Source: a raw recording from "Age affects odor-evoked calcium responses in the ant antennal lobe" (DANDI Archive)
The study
The authors image odour-evoked calcium in the antennal lobe of living clonal raider ants (Ooceraea biroi), asking whether odour coding differs between ants about two weeks old (nurse-like) and two months old (forager-like). Ants received five general odorants, two alarm pheromones or paraffin oil solvent; odours were at 3% or 48%.

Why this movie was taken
It is one trial of that collection, not selected for what it shows and possibly uneventful. A 60-day-old worker (clonal line B; ie1-DsRed, ObirOrco-QF2, 15xQUAS-GCaMP6s) receives 48% ethanol, a general odorant, triggered from 2.4 to 7.4 s. Two-photon GCaMP6s reports calcium in Orco-positive olfactory sensory axons in the glomeruli of the right antennal lobe (up lateral, right anterior, though the picture may be rotated or mirrored). Top row: mean of 4 planes, 25-70 µm deep; bottom: 4 planes, 85-130 µm; other glomeruli are missed. Left: fluorescence, contrast set per row. Right: dF/F against the first 3 volumes (dark grey none, brighter a rise, black a fall). 40 volumes, 1.21 s apart, 0-47.18 s; 0.385 µm per pixel. Planes are aligned in x and y only: depth shifts can cause flicker or mottling, and bleaching slow dimming.

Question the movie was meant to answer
Does calcium in any glomeruli change around the ethanol stimulus, and if so where, when and for how long?

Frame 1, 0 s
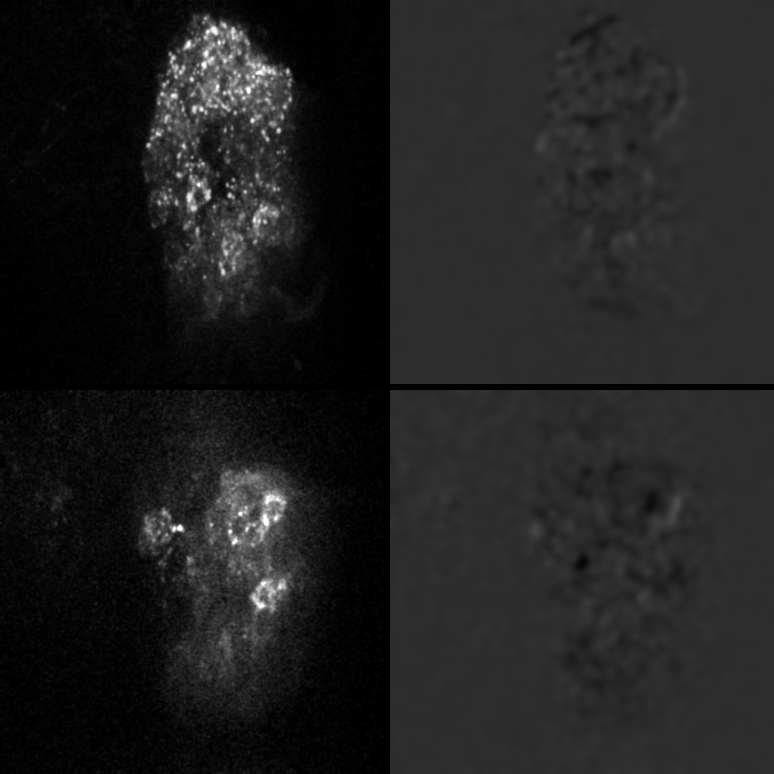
The olfactory sensory neurons of this forager-age worker are at rest, 2.4 s before ethanol is triggered. Their cell bodies sit in the antenna, and their axons end in the antennal lobe, where, in insects generally, neurons expressing the same receptor converge on one glomerulus and pass their signal to projection and local neurons. Each receptor works with the co-receptor Orco as an odour-gated cation channel, so a suitable odour makes the neurons fire and calcium enters their terminals through voltage-gated channels. GCaMP6s reports that presynaptic calcium, and only in Orco-positive axons. The trial asks which glomeruli, if any, a strong general odorant recruits.

Resting GCaMP6s already outlines the input: terminals form a dense punctate field across the shallower lobe, while deeper a few glomeruli stand out as bright rims around dimmer cores, as expected if sensory axons end mostly in the glomerular shell. Brightness here mixes reporter level, axon density and resting calcium, so it does not rank activity. No glomerulus shows a coherent rise in dF/F. The paired rise and fall beside one deep glomerulus is more likely slight tissue movement than calcium, and this volume is itself part of the baseline.

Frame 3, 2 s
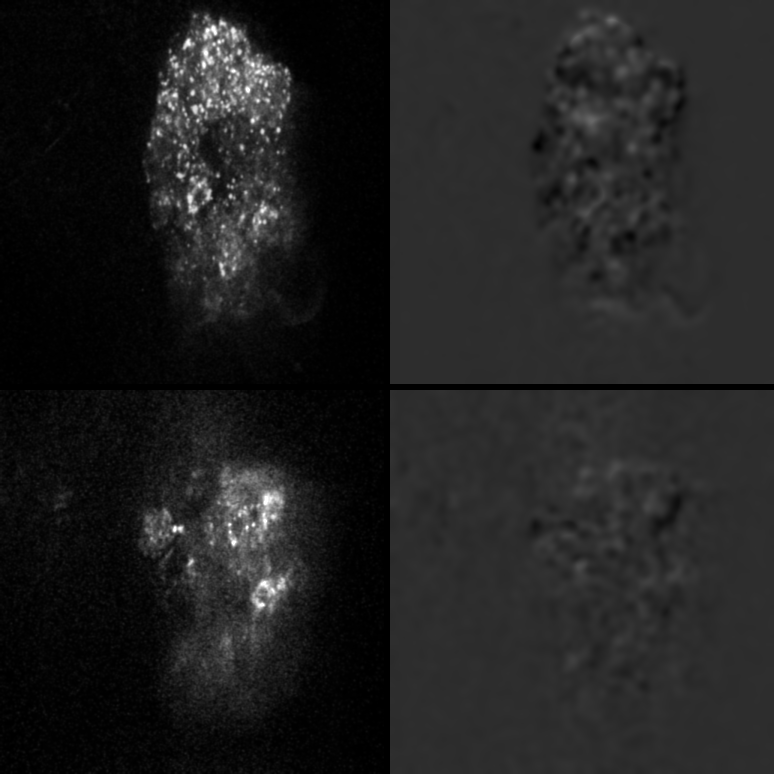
The sensory axons still show no odour response as the ethanol trigger arrives, but the lobe itself has probably shifted slightly. Small rises and falls now interleave across the whole shallow lobe, with falls along its flanks and faint rises at its far edges. One deep glomerulus loses its clear ring and appears as a solid patch beside a fall in dF/F, as if the focal plane now cuts its shell rather than its core. Calcium entering the terminals of one receptor type should instead lift a whole glomerulus while its shape stays the same. Muscle activity, haemolymph pumping or gut movement could displace the brain this way; the movie cannot say which.

This volume is the last of the three that define the baseline, so departures in one must be offset in the others: a shallow patch that was low a second ago is now high. That sets the size of fluctuation a real response must exceed. Odour also needs time to reach the antenna, so silence here does not yet mean ethanol is ineffective.

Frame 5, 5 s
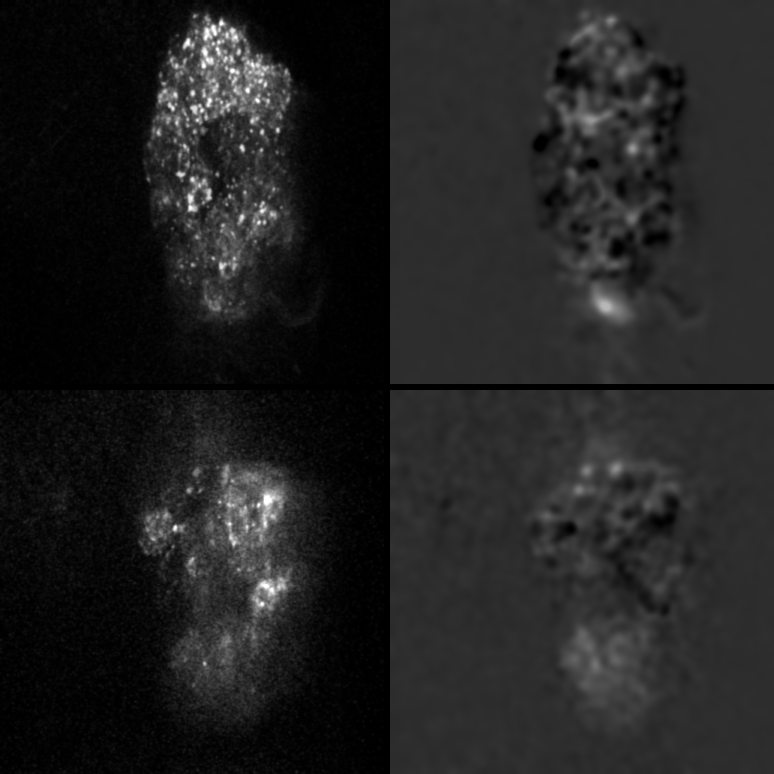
Ethanol has probably now recruited a localised group of sensory axons at the medial end of the lobe, if the stated orientation holds. In the shallower planes one compact, glomerulus-sized patch rises sharply in dF/F and its terminals become visible as a small ring. Beneath it, a broader, weaker rise has two or more lobes, which could be several neighbouring glomeruli or out-of-focus signal from one. Neither rise was clear at 3.6 s, so onset falls within about one volume, 1.2 to 2.4 s after the trigger. That lag combines odour delivery with axonal firing and GCaMP6s kinetics.

This fits calcium entering terminals of one or a few receptor types: a whole compartment brightens without a matching fall beside it. Elsewhere, the stronger mottling and the dark oblique line across the deep glomeruli look like continued tissue displacement, not inhibition. Movement could still add to the medial rise, so its persistence matters.

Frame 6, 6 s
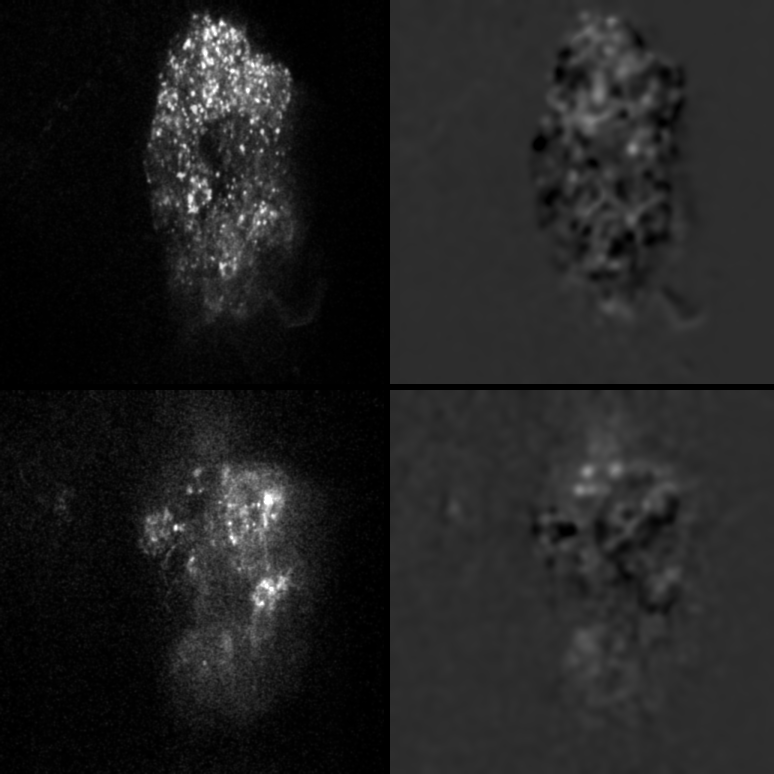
The medial sensory axons are already losing their calcium rise, although the ethanol trigger has more than a second to run. The compact shallow glomerulus drops from a mean dF/F rise of about 40% to 7% within one volume, and its terminals dim back toward rest. The broader rise beneath it weakens too, but less completely, from about 13% to 4%.

So steep a fall means calcium entry largely stopped soon after the last volume, if calcium made the rise. GCaMP6s could follow it: in mouse sensory neurons its signal decays with a time constant near 0.7 s (PMC5898788), though it may be slower in a cooler ant. Receptor adaptation or GABAergic presynaptic inhibition, known in other insects, could cut entry short, as could a brief odour pulse at the antenna; this trial cannot separate them.

The shallow mottling keeps almost the same pattern across both volumes while the medial patch collapses, which weakens the idea that lateral tissue shift made the rise. Local depth movement remains possible. In the deeper lobe, the bright puncta at the lateral margin have been growing since about 2 s, before ethanol could act, so they and the adjacent rises and falls around brighter glomeruli look like displacement, not recruitment.

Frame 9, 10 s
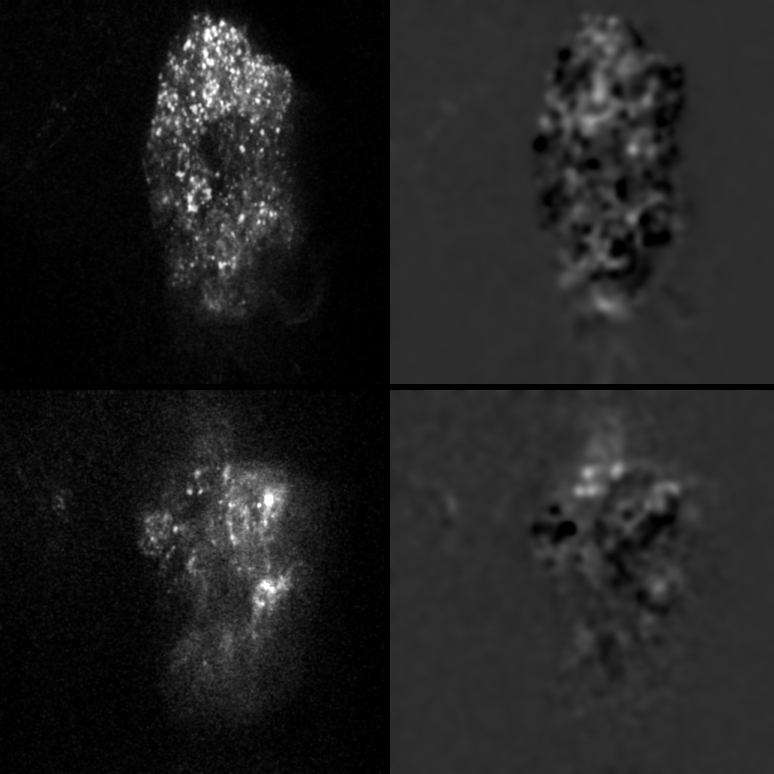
The medial rise has returned in the shallower lobe, now about 2 s after the ethanol trigger ended, but probably through tissue moving in depth rather than a second burst of axonal calcium entry. The compact shallow patch faded out by 8.5 s, then reappeared within one volume with its terminals visible again, about half as strong as at 5 s. In that same step, the broad rise beneath it, which had persisted from 6 to 8.5 s, fell to or slightly below baseline. A shift carrying one glomerulus toward the shallower planes would produce this exchange; an off-response in its sensory neurons, with a separate decline below, remains possible.

The shallow half of the 5 s event therefore can recur without ethanol, which lowers my confidence that it was odour recruitment. The two events still differ: at 5 s both depths rose together and the falls beside the patch did not grow, whereas now the surrounding falls are deeper, so an ethanol response may be mixed into the first. Elsewhere, the deep lateral spots and neighbouring falls persist in place, as expected from a lasting displacement from the baseline position.

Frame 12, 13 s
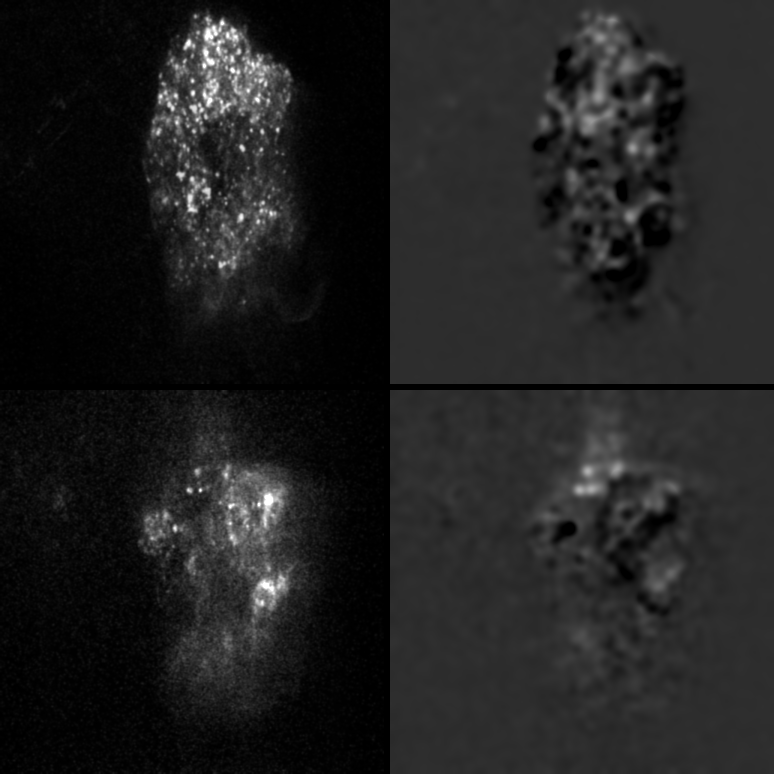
The medial axons show no sustained calcium signal 3 to 6 s after the ethanol trigger ended, and the antennal lobe is probably still shifting in depth. The compact shallow glomerulus loses its dF/F rise within one volume, regains a faint partial ring at 12 s, then is gone again by 13 s. The tissue beneath it does the opposite: it dips when the shallow patch is present and lifts weakly when it is absent. The bright-rimmed anterior glomerulus of the deeper lobe rises and falls in step with that deep tissue, brightest at 11 and 13 s, and the isolated posterior glomerulus follows the same alternation more weakly.

One shared movement explains this better than separate receptor types switching on and off, especially since the shallow patch drops below its baseline at 11 and 13 s, which decay of a calcium rise alone would not do. Pumping or muscle activity could drive it; sampling every 1.21 s could disguise a faster rhythm. This strengthens the movement reading of the 10 s return, but does not exclude a small response at 5 s, when both depths rose together. The deep lateral spots stay in place, so they remain poor evidence of recruitment.

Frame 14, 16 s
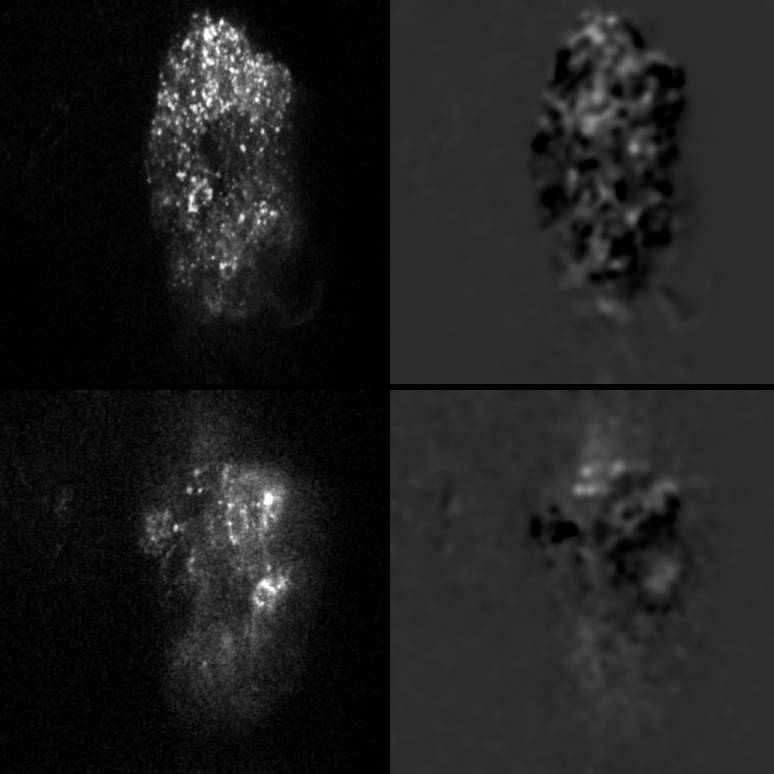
The antennal lobe is probably still moving in depth, with no sustained ethanol response in its sensory axons about 8 s after the trigger ended. At 15 s the deeper medial tissue lifts to a clear, lobed dF/F rise while the compact shallow glomerulus stays absent. One volume later, that deep rise spreads out and weakens as a faint shallow patch returns at its usual place. The same exchange has now recurred well outside the stimulus, which favours displacement over a prolonged off-response, though spontaneous firing is not excluded.

The isolated posterior glomerulus drops about 10% below baseline at 16 s, its terminals dimmer, as if its shell had left the imaged planes. Inhibition could also lower resting calcium, but would not by itself explain the exchange between depths. At 15 s this glomerulus and the bright-rimmed anterior one both slipped slightly while the medial tissue was rising, so neither stays coupled to that tissue as they seemed to be at 13 s; the lobe may tilt or deform rather than shift as one block.

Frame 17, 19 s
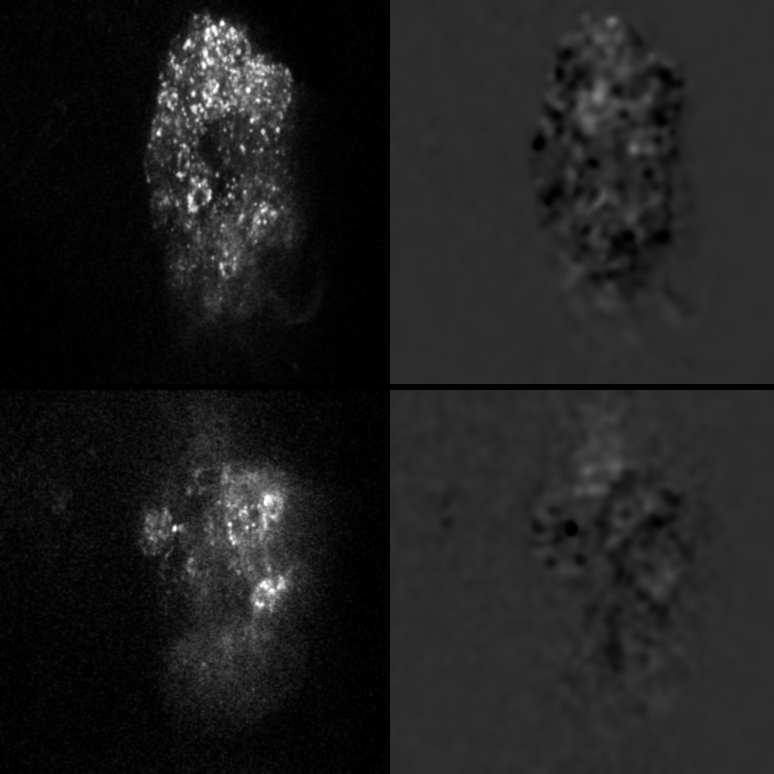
The antennal lobe is probably settling back toward its baseline position, with no sign of a lasting ethanol response in the sensory axons. By 19 s, rises and falls shrink together: the shallow mottling softens, the lateral deep spots fade and the isolated posterior glomerulus regains about half of its lost signal. Calcium clearing from active terminals would remove only rises, so this shared recovery supports the view that those spots were displacement, although they had seemed fixed.

The compact medial glomerulus brightens strongly again at 17 s, almost 10 s after the trigger ended, to nearly two-thirds of its 5 s strength, while the tissue beneath it falls slightly below baseline. At 18 s the shallow rise is nearly gone and the deep tissue lifts weakly. This late repeat further weakens the shallow part of the 5 s rise as evidence for ethanol, though spontaneous firing could contribute; it does not reproduce the deep rise seen then. At 19 s both depths are low, the shallow patch only faint, so vertical exchange alone does not explain every volume; tilt or deformation probably also matters.

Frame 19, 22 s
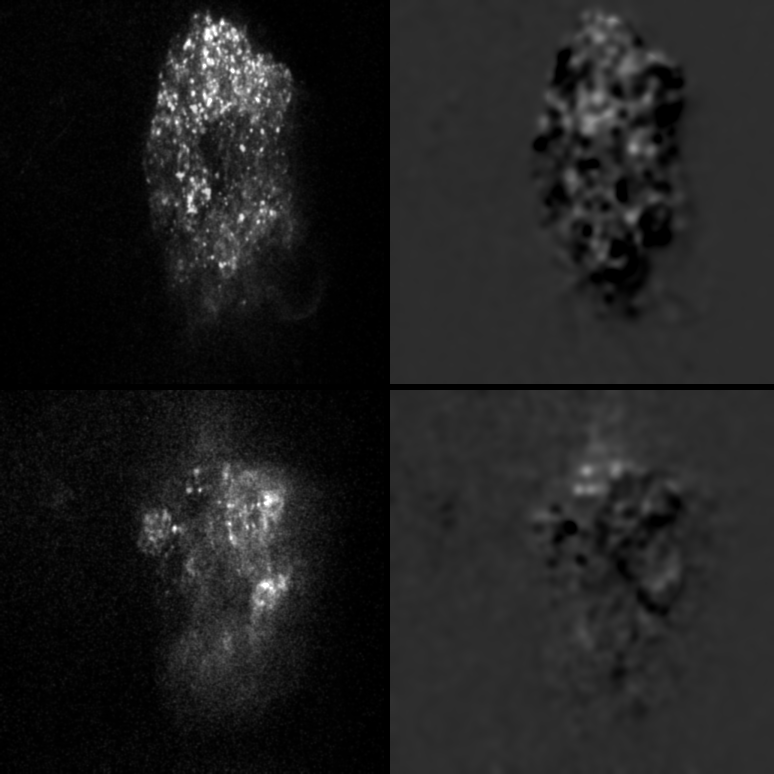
The antennal lobe is moving away from its baseline position again, and its sensory axons show no new ethanol response about 15 s after the trigger ended. My 19 s view that the tissue was settling back was premature. Rises and falls in the shallower lobe deepen together from 19 to 22 s, mostly at the same places, as if the earlier displacement were returning over two volumes.

Several glomeruli change outline as well as brightness. A shallow ring on the posterior side breaks up, and a deep anterior glomerulus loses its clear core, which suggests that the planes now cut their shells differently. Calcium changes would leave that anatomy in place. The deep lateral spots also strengthen.

The medial shallow tissue falls well below baseline, without its compact rise. The tissue beneath it dips as well at 21 s and only returns to about baseline at 22 s, so both depths are low together and no exchange is seen here. Reduced resting calcium could contribute there, but movement explains the simultaneous gains elsewhere more simply; bleaching would not produce them.

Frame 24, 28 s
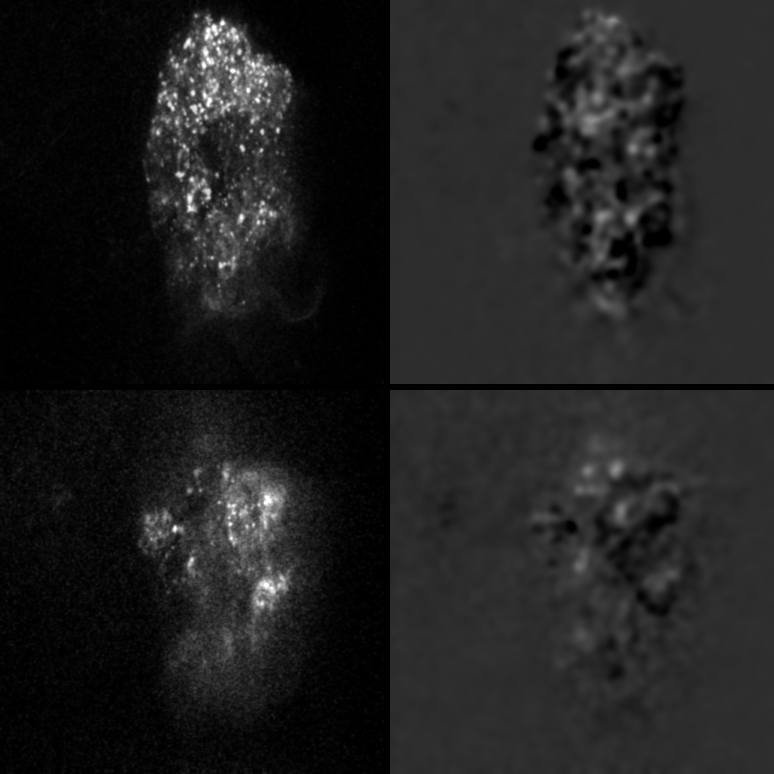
Two small deep groups of sensory terminals brighten at 28 s, about 20 s after the ethanol trigger ended. One lies between the isolated posterior glomerulus and its larger neighbours, the other inside a large anterior glomerulus. Both were at or below baseline at 25 s and stand nearly 20% above it now, brightening in place where faint terminals were already visible. Spontaneous calcium in a few axons could do this. But the bright stalk beside the isolated glomerulus recovers part of its loss over the same volumes, so a local shift of the planes could contribute. The delay is too long for a direct odour response.

Elsewhere the axons show no sustained ethanol response. The shallow mottling and deep lateral spots largely keep their places, so this displacement lasts longer than the medial swings. The deep medial tissue lifts slightly at 23 s, dips below baseline at 24 and 25 s, then recovers unevenly. The compact shallow patch stays absent through that dip and returns weakly at 28 s, with a few terminals visible again. Both depths being low together does not fit my simple exchange between them; the tissue probably also tilts or deforms, or moves out of the sampled planes, though a fall in resting calcium remains possible.

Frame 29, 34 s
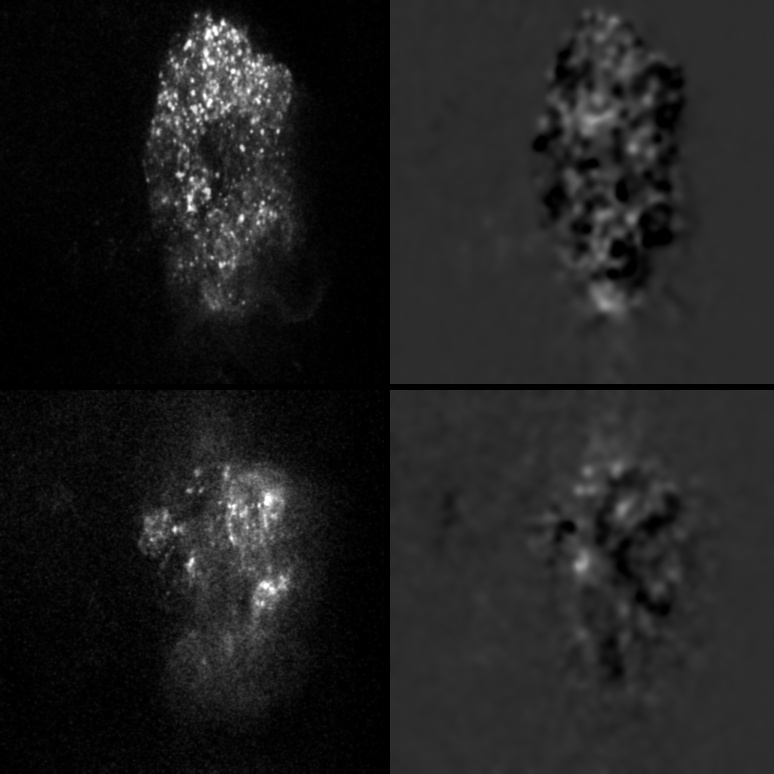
The medial end of the antennal lobe repeats its exchange between depths, almost 27 s after the ethanol trigger ended, so tissue movement remains the likeliest cause. The compact shallow glomerulus is absent or faint from 29 to 33 s, then rises strongly within one volume at 34 s. In that same step, the tissue beneath it passes from a weak rise at 33 s to slightly below baseline. A recurrence this late, resembling those at 10 and 17 s, further lowers confidence that the shallow part of the 5 s rise was evoked by ethanol. Spontaneous firing could lift the shallow terminals, but would need a separate cause for the loss below.

The small deep spot between the isolated glomerulus and its larger neighbours nearly doubles its rise between 28 and 29 s, to about 34%, then holds steady through 34 s. The site inside the large anterior glomerulus holds its gain as well. The plateau does not follow the medial swings, and the tissue around the spot stays near baseline, so a few terminals holding raised calcium are at least as likely as axons brought into the planes. The joint start of the two sites still leaves a local shift possible. The little-changed shallow mottling suggests the rest of the lobe keeps its displaced position.

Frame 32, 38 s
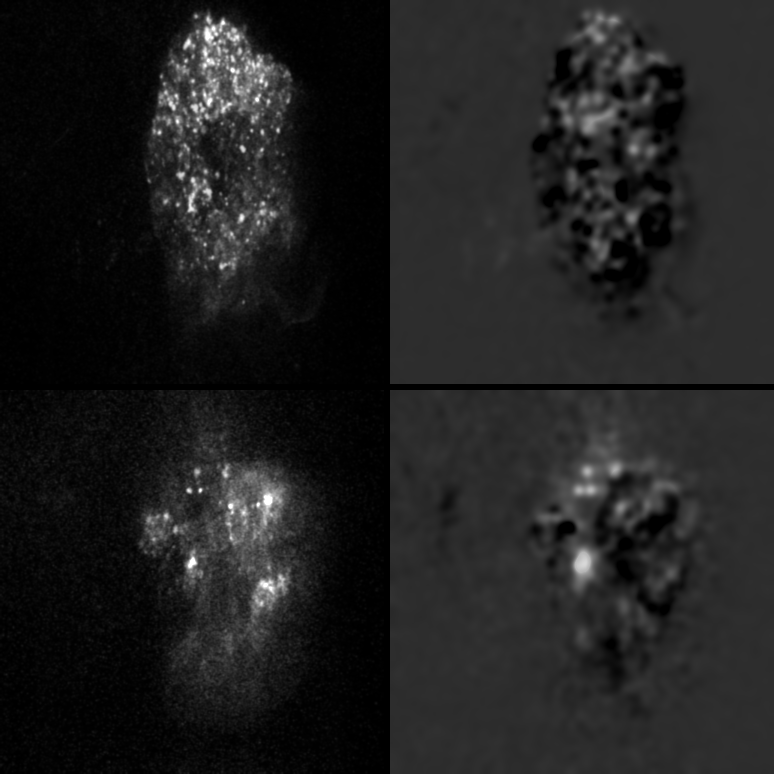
A small group of deep sensory axons, between the isolated glomerulus and its larger neighbours, now holds a stronger signal, but about 30 s after the ethanol trigger ended it is unlikely to be an odour response. Its dF/F climbs in steps, from about 35% at 34 s to 54% at 35 s and nearly 70% at 38 s, as its terminals brighten in place. The tissue around it rises only by a few percent, and the site in the large anterior glomerulus, which started with it, does not follow. A selective, sustained rise like this fits calcium in a few axons firing spontaneously. The lateral puncta also strengthen, so some depth drift is under way and could add to it.

The medial lobe moves on a faster timescale. Its compact shallow glomerulus disappears at 35 s, returns more weakly at 36 s and is gone at 38 s. The tissue beneath barely changes between 35 and 36 s and is darkest at 38 s, when the patch is absent, so this swing is not an exchange between depths; tilt or deformation fits better. The deep spot ignores the alternation, so at least two processes are at work: a slow local rise, and a faster medial movement that sampling may alias.

